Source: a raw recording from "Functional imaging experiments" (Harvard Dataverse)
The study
Two-photon imaging of one mushroom body output neuron type per fly (MBON03, MBON04 or MBON22) in 27 tethered Drosophila on an air-supported ball. Each fly has five 5-minute trials: alone (control), before (in trials with a second fly, it waits out of sight), during (just let in), 1 h after and 2 h after.

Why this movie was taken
It is trial 4 of 5 for one adult female, apparently group-housed (inferred from "gro"), 1 h after a second fly entered and still together. It is one of many recordings and was not chosen for its content. MBON22 (MBON-calyx) neurites express GCaMP6s and tdTomato. Three panels show one single-plane field: top, green, GCaMP6s (calcium); middle, GCaMP6s dF/F, black (0 or less) through purple and orange to pale yellow (1.5 or more), F0 being each pixel's 20th percentile, with dim pixels damped; bottom, magenta, tdTomato, calcium-insensitive. 300 frames, 1.00 s apart, each the mean of 8 raw frames; 0.386 µm/pixel; orientation unknown. Aligned on tdTomato and smoothed; exposed edges are filled by reflection. Drift, deformation and bleaching are uncorrected, so changes shared with tdTomato may not be calcium. The authors excluded the first minute because laser onset appeared to affect fluorescence. No timed stimulus; walking and encounters are not shown.

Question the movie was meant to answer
Does calcium in MBON22 neurites change over this trial, where and when, and is any change independent of tdTomato?

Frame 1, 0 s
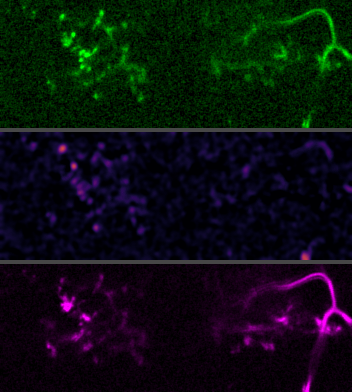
MBON22 is a mushroom body output neuron whose arbor in the calyx can sample Kenyon cells, the sparse-coding neurons that receive olfactory and other sensory input there. As in other neurons, synaptic drive or spiking should admit calcium and brighten GCaMP6s, which decays over about a second or more, while tdTomato reports only how much neurite lies in the plane. The plane cuts a scattered, beaded arbor on one side and, on the other, a smooth arching neurite that meets other branches at a fork beside small knobbly endings. Which of these are dendrites or axon terminals cannot be settled from one unoriented section. The trial asks whether this neuron's calcium changes an hour into living with a companion.

The cell starts with low, patchy GCaMP6s elevation: a few beads in the scattered arbor and the neurite segment at the field's edge stand well above their own baseline, the arch only weakly, and most other branches little. Beads in the scattered arbor are also bright in GCaMP6s relative to tdTomato, whereas the process descending from the fork is the reverse, which could reflect resting calcium or merely unequal indicator levels. Laser onset can raise fluorescence now, so this is not yet evidence of social activity.

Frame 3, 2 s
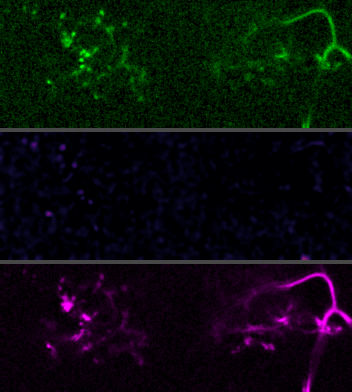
MBON22's initial GCaMP6s elevation collapses across most of the scattered arbor within the first second, then fades further by 2 s. The two brightest beads and the neurite segment at the field's edge fall more gradually and stay above their baselines. Most of these structures keep similar tdTomato brightness, so loss of neurite from the plane does not readily explain the whole drop. Falling calcium, as cytosolic calcium is pumped out and GCaMP6s releases it, would fit, but so would a laser-onset transient in the indicator; the speed and near-simultaneous fall do not separate them.

The plane also samples slightly different neurite: the arch's doubled outline in tdTomato becomes single, and the side branch leading from it fades in both signals. One bead at the arbor's outer margin brightens in GCaMP6s at 2 s, but it sharpens in tdTomato too, so this is probably tissue movement rather than a local calcium rise.

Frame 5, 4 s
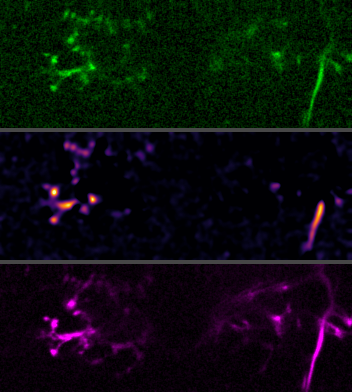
MBON22 shows no calcium rise here that can be separated from movement. The brain has probably shifted in depth, so the plane now cuts different parts of the same arbor. The arch is still strong at 3 s, then by 4 s fades to a faint trace in tdTomato and almost disappears in GCaMP6s, while the process descending from the fork comes into the plane. That process's dF/F seems to climb from the field's edge toward the fork, resembling a spreading calcium wave, but tdTomato fills in along the same path. In the scattered arbor, a short branch with knobbly endings likewise appears in both signals, accounting for its high dF/F.

Walking or muscle contraction could move the brain this way, though behaviour is not shown. A smaller calcium change could be hidden underneath. The process's GCaMP6s is strong once in plane, so its earlier dimness relative to tdTomato need not mean low resting calcium.

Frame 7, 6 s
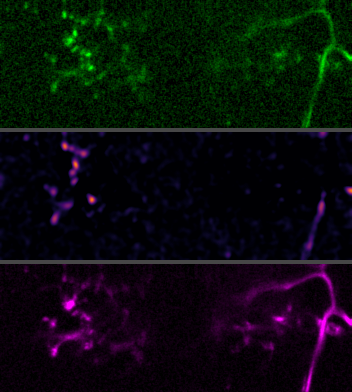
MBON22's arbor is probably sliding back toward its earlier depth, so most of the change reflects which neurites lie in the plane rather than what the neuron is signalling. The arch and the side branch leaving the fork return stepwise at 5 and 6 s in both GCaMP6s and tdTomato, while the knobbly branch in the scattered arbor fades in both. The restored arch shows almost no dF/F, so its calcium signal is near its own baseline. The side branch's dF/F rises where it reaches the field's edge, but tdTomato strengthens there too.

The process descending from the fork loses much of its dF/F, and its tdTomato roughly halves over the same 2 s, so departure from the plane explains the fall without a calcium decline. A short chain of beads in the scattered arbor stays elevated, with one bead brightening slightly, and a separate bead near the fading branch also stays elevated. These could retain locally raised calcium, but such small beads are easily affected by refocusing. No coordinated rise across the neuron is evident.

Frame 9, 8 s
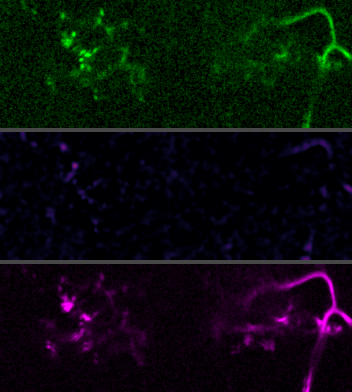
MBON22 loses most of its apparent calcium elevation within one second, but its neurites are also leaving the plane, so a brain shift explains much of this better than a coordinated drop in activity. Between 6 and 7 s the knobbly branch breaks up into fragments in tdTomato as its dF/F vanishes, and the process descending from the fork dims in both signals, fading further along its middle by 8 s. The arch sharpens in both, so its faint dF/F rise is not clear evidence of calcium entry.

The side branch at the field's edge and the bead chain beside the brightest tdTomato cluster also lose dF/F, though tdTomato stays strong there. A local calcium decline could contribute, but slight refocusing could do the same. Beads in the middle of the scattered arbor remain bright in GCaMP6s with little dF/F, so that brightness is close to their own baseline, reflecting resting calcium or indicator content rather than a new response.

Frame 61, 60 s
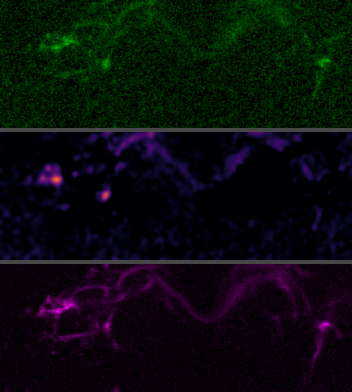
MBON22's GCaMP6s recovers and then splits by branch over this interval, in ways tdTomato does not follow. From about 11 s to 23-29 s the labelled neurites brighten in GCaMP6s, by roughly a quarter in the arch and two thirds in the endings near the fork, while tdTomato at the usual depth stays within about 10%. Rising calcium would fit, but slow recovery from laser onset would too. The arch, fork, endings and outer beads then dim by about a fifth at 31-44 s, partly recover near 48 s and are low again at 58 s, when the arch and fork are clearly weaker than at 8 s. The arbor's inner forked branch instead stays bright, so the later dimming is not a field-wide loss of signal.

Depth shifts interrupt this repeatedly, at 12-13, 30, 37-39 and 56 s: the process descending from the fork and a short branch with knobbly endings reach the highest dF/F as both fill with tdTomato, repeating the shift seen at 4 s. By 59-60 s a larger shift has taken away the arch, exposing a long, sinuous fibre between the two labelled regions. It may link them, though whether one cell forms both is unknown. The two high-dF/F spots then lie on tdTomato-bright neurite newly in plane, so they are not evidence of firing.

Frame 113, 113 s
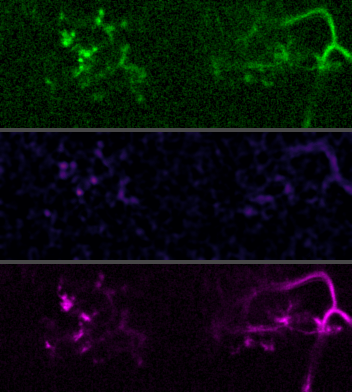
MBON22 returns to its usual arbor picture with its GCaMP6s restored. By 66-70 s the arch, fork and outer beads are well above their 58 s level, more than tdTomato accounts for, and they then vary around that level without a further sustained rise. The large shift, which came and went between 59 and 64 s, was therefore reversible brain movement rather than damage or lasting loss of neurite. GCaMP6s is still strong relative to tdTomato in the arbor's inner forked branch, which suggests a stable difference in resting calcium or indicator content.

The brightest dF/F, at 72 s in the process descending from the fork and the knobbly outer branch, is another depth shift, since tdTomato rises severalfold in the process while the arch nearly vanishes. Smaller versions follow at 79, 88, 99 and 107-108 s, each over within a few seconds. A movement recurring about every 10 s could be muscular, though behaviour is not shown. From 109 to 113 s, weak dF/F in the inner branch and the endings near the fork waxes and wanes with little net change.

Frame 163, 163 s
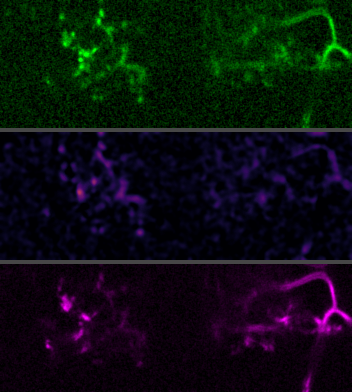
MBON22's labelled neurites now fluctuate as two groups, which brain movement does not readily explain. The arch, fork, endings near the fork and outer beads change together: GCaMP6s dips by about a fifth relative to tdTomato at 118-119 s and peaks at 128-130 s. Between 139 and 147 s they hold or rise, while the arbor's inner forked branch loses about a quarter of its GCaMP6s with almost unchanged tdTomato. At 153-156 s the inner branch climbs by about half from this low, as the first group falls back, and it stays high to 163 s. At 157-158 s the endings near the fork also brighten modestly, then subside.

Synaptic drive or spiking that reaches some branches and not others would fit, and so would two labelled cells whose neurites intermingle. A global change in detection would not move the groups in opposite directions. Depth is still a caution, because the inner branch's rise comes as the plane settles, although its low began before that shift. The brightest dF/F, at 123 s, is a large depth shift that nearly removes the arch and floods the process and outer branch with tdTomato; shifts at 115, 131, 148-153 and 161-162 s are smaller.

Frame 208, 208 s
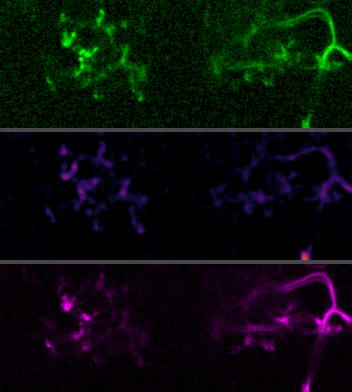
MBON22's inner forked branch keeps its raised GCaMP6s across this interval, about a tenth to a third above its whole-trial norm whenever the plane is steady, while its tdTomato stays within a few per cent of its own. This is a plateau lasting more than 40 s rather than a brief flicker. The arch, fork, outer beads and endings near the fork do not share it: they dip at 180 s, when the fork and outer beads lose about a fifth relative to tdTomato. Both groups then rise together by 183-184 s and dip or fall back within several seconds. After the brain settles at 204-205 s, the inner branch and the endings climb together again by 207 s, with little tdTomato change. Calcium entry in both groups at once would fit these joint rises, though the second follows a large displacement and could include resettling tissue.

Depth shifts keep recurring, about every 8-10 s. The largest, at 201-203 s, fills the arbor's outer branch and the process descending from the fork with tdTomato as the arch fades, and reverses by 204 s. At 208 s the arch's tdTomato outline doubles, so renewed movement makes the bright spot at the field's edge unreliable as a calcium signal.

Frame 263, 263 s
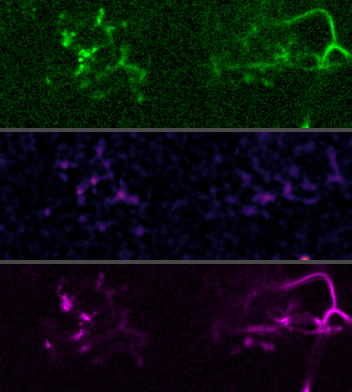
MBON22 now shows its longest shared GCaMP6s elevation outside the inner branch. Whenever the plane is steady from 218 to 232 s, the endings near the fork are usually about a fifth to a third above their norm, while their tdTomato is only a few per cent up; the arch and fork hold their GCaMP6s as their tdTomato falls below norm. Persistent synaptic drive or spiking would fit. The inner branch behaves differently: it is high at 223 s, about 15% below its norm at 228-229 s and back by 232 s, with similar tdTomato. The elevation has gone by 236-239 s.

A shorter rise follows at 256-259 s, when the endings, fork and outer beads brighten relative to tdTomato in both labelled regions; by 262-263 s they are lower in a similar plane. Each elevation spans or ends near a depth shift, so movement and activity may be coupled, or some refocusing may remain. The strongest dF/F belongs to the shifts themselves, at 210, 226, 234 and 260 s, of which 234 s is the largest: the knobbly outer branch and the process descending from the fork fill with tdTomato as the arch fades, then reverse within seconds.

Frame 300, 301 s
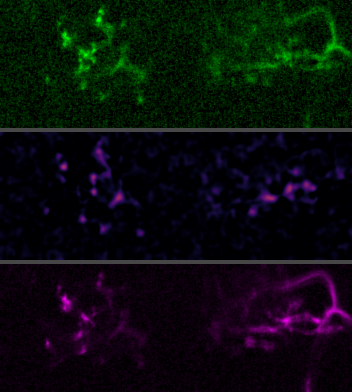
MBON22 ends the trial with another shared GCaMP6s elevation that subsides in the last seconds. Through 277-296 s, when the plane is steady, the endings near the fork are usually brighter relative to tdTomato than the rest of their norm, and at 295 s the endings, fork and outer beads are all about 10-25% up. The bead brightening at that moment is therefore part of a wider rise, not one isolated bead. By 299-301 s the ratio in the fork and outer beads has dropped to or below its norm, so no raised level is carried to the end. The inner branch follows its own course, being dim at 277-281 s and near normal from 285 s.

These elevations fit brief calcium entry shared by separated branches, but the 295 s peak comes just before a depth shift, so some coupling to movement cannot be excluded. The shifts continue, at 267, 275, 281, 291 and 296-298 s. The one at 281 s displaces the arbor most: the arch and endings nearly vanish and another stretch of the scattered arbor comes into plane. At 297 s tdTomato again fills the process descending from the fork and the outer branch, so their high dF/F is not independent of depth. At 301 s the arch is dim in both signals.

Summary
MBON22 is a mushroom body output neuron that can collect Kenyon cell and other input in the calyx. Spiking or synaptic drive should admit calcium and brighten GCaMP6s, while tdTomato reports how much neurite lies in the plane. Two things happen at once. The brain is displaced about every 8-9 s, and at each large shift (4, 12-13, 30, 37-39, 56, 72, 123, 131, 194, 201-203, 210, 226, 234, 260, 267, 281 and 297 s among others) the process descending from the fork and the outer branch gain the highest dF/F as they fill with tdTomato. At 59-63 s larger shifts expose a sinuous fibre. Between shifts, GCaMP6s rises and falls by roughly 10-30% without matching tdTomato. After an initial fall in 1-2 s and a recovery from about 11 s, possibly laser-onset effects, the arch, fork, endings near the fork and outer beads dip at 31-44, 58, 118-119 and 180 s and rise at 128-130, 218-232, 256-259 and 295 s. The arbor's inner forked branch follows a different course, low at 144-152 s and high from about 155 to 200 s. tdTomato fades by about a quarter overall, probably bleaching, so a slow rise in their ratio is not calcium.

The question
Yes, modestly. The largest dF/F events are depth shifts and are not independent of tdTomato. In steady frames, however, the GCaMP6s/tdTomato ratio of the two labelled regions rises and falls together (correlation about 0.8), and local tdTomato does not predict it in the branches tested. Calcium is the likeliest cause, though residual movement effects or another influence on GCaMP6s remain possible, since the ratio tends to peak just before a shift and fall after it. Similar co-fluctuations occur in this fly's other four trials, including alone, so they do not depend on the companion. With no walking or encounter record, none can be assigned to an encounter.

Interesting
1. The depth shifts recur with a period near 8-9 s through most of the trial; the main image motion in this fly's other four trials is slower and less regular. A rhythmic body movement, perhaps of gut, abdomen or proboscis, may displace the brain. Confidence is high in the rhythm, but the cause is a guess. Body video with volumetric tdTomato imaging would test it.

2. The neurites fall into two sets. The arch, fork, endings and outer beads have low GCaMP6s relative to tdTomato and fluctuate together; the inner branch and its neighbours have a two- to threefold higher ratio and fluctuate separately, slightly opposed. The ratio pattern recurs in all five trials. Two cells may intermingle here, for instance the MBON22 of each hemisphere, since there is one per side (PMC4273436); compartments of one cell are the alternative. Confidence is good in the two sets, low in the cause. The inner branch also varied more here than in the other trials, but this trial moved often and is one fly. Single-cell labelling in two colours would test it.

3. The sinuous fibre at 59-63 s may join the two labelled regions and carry signals between arbors or hemispheres, which could explain why both contain co-fluctuating neurites. That it is one cell's link is uncertain. A z-stack and single-cell labelling would show this, and odour-evoked imaging at both ends could test whether signals travel along it.

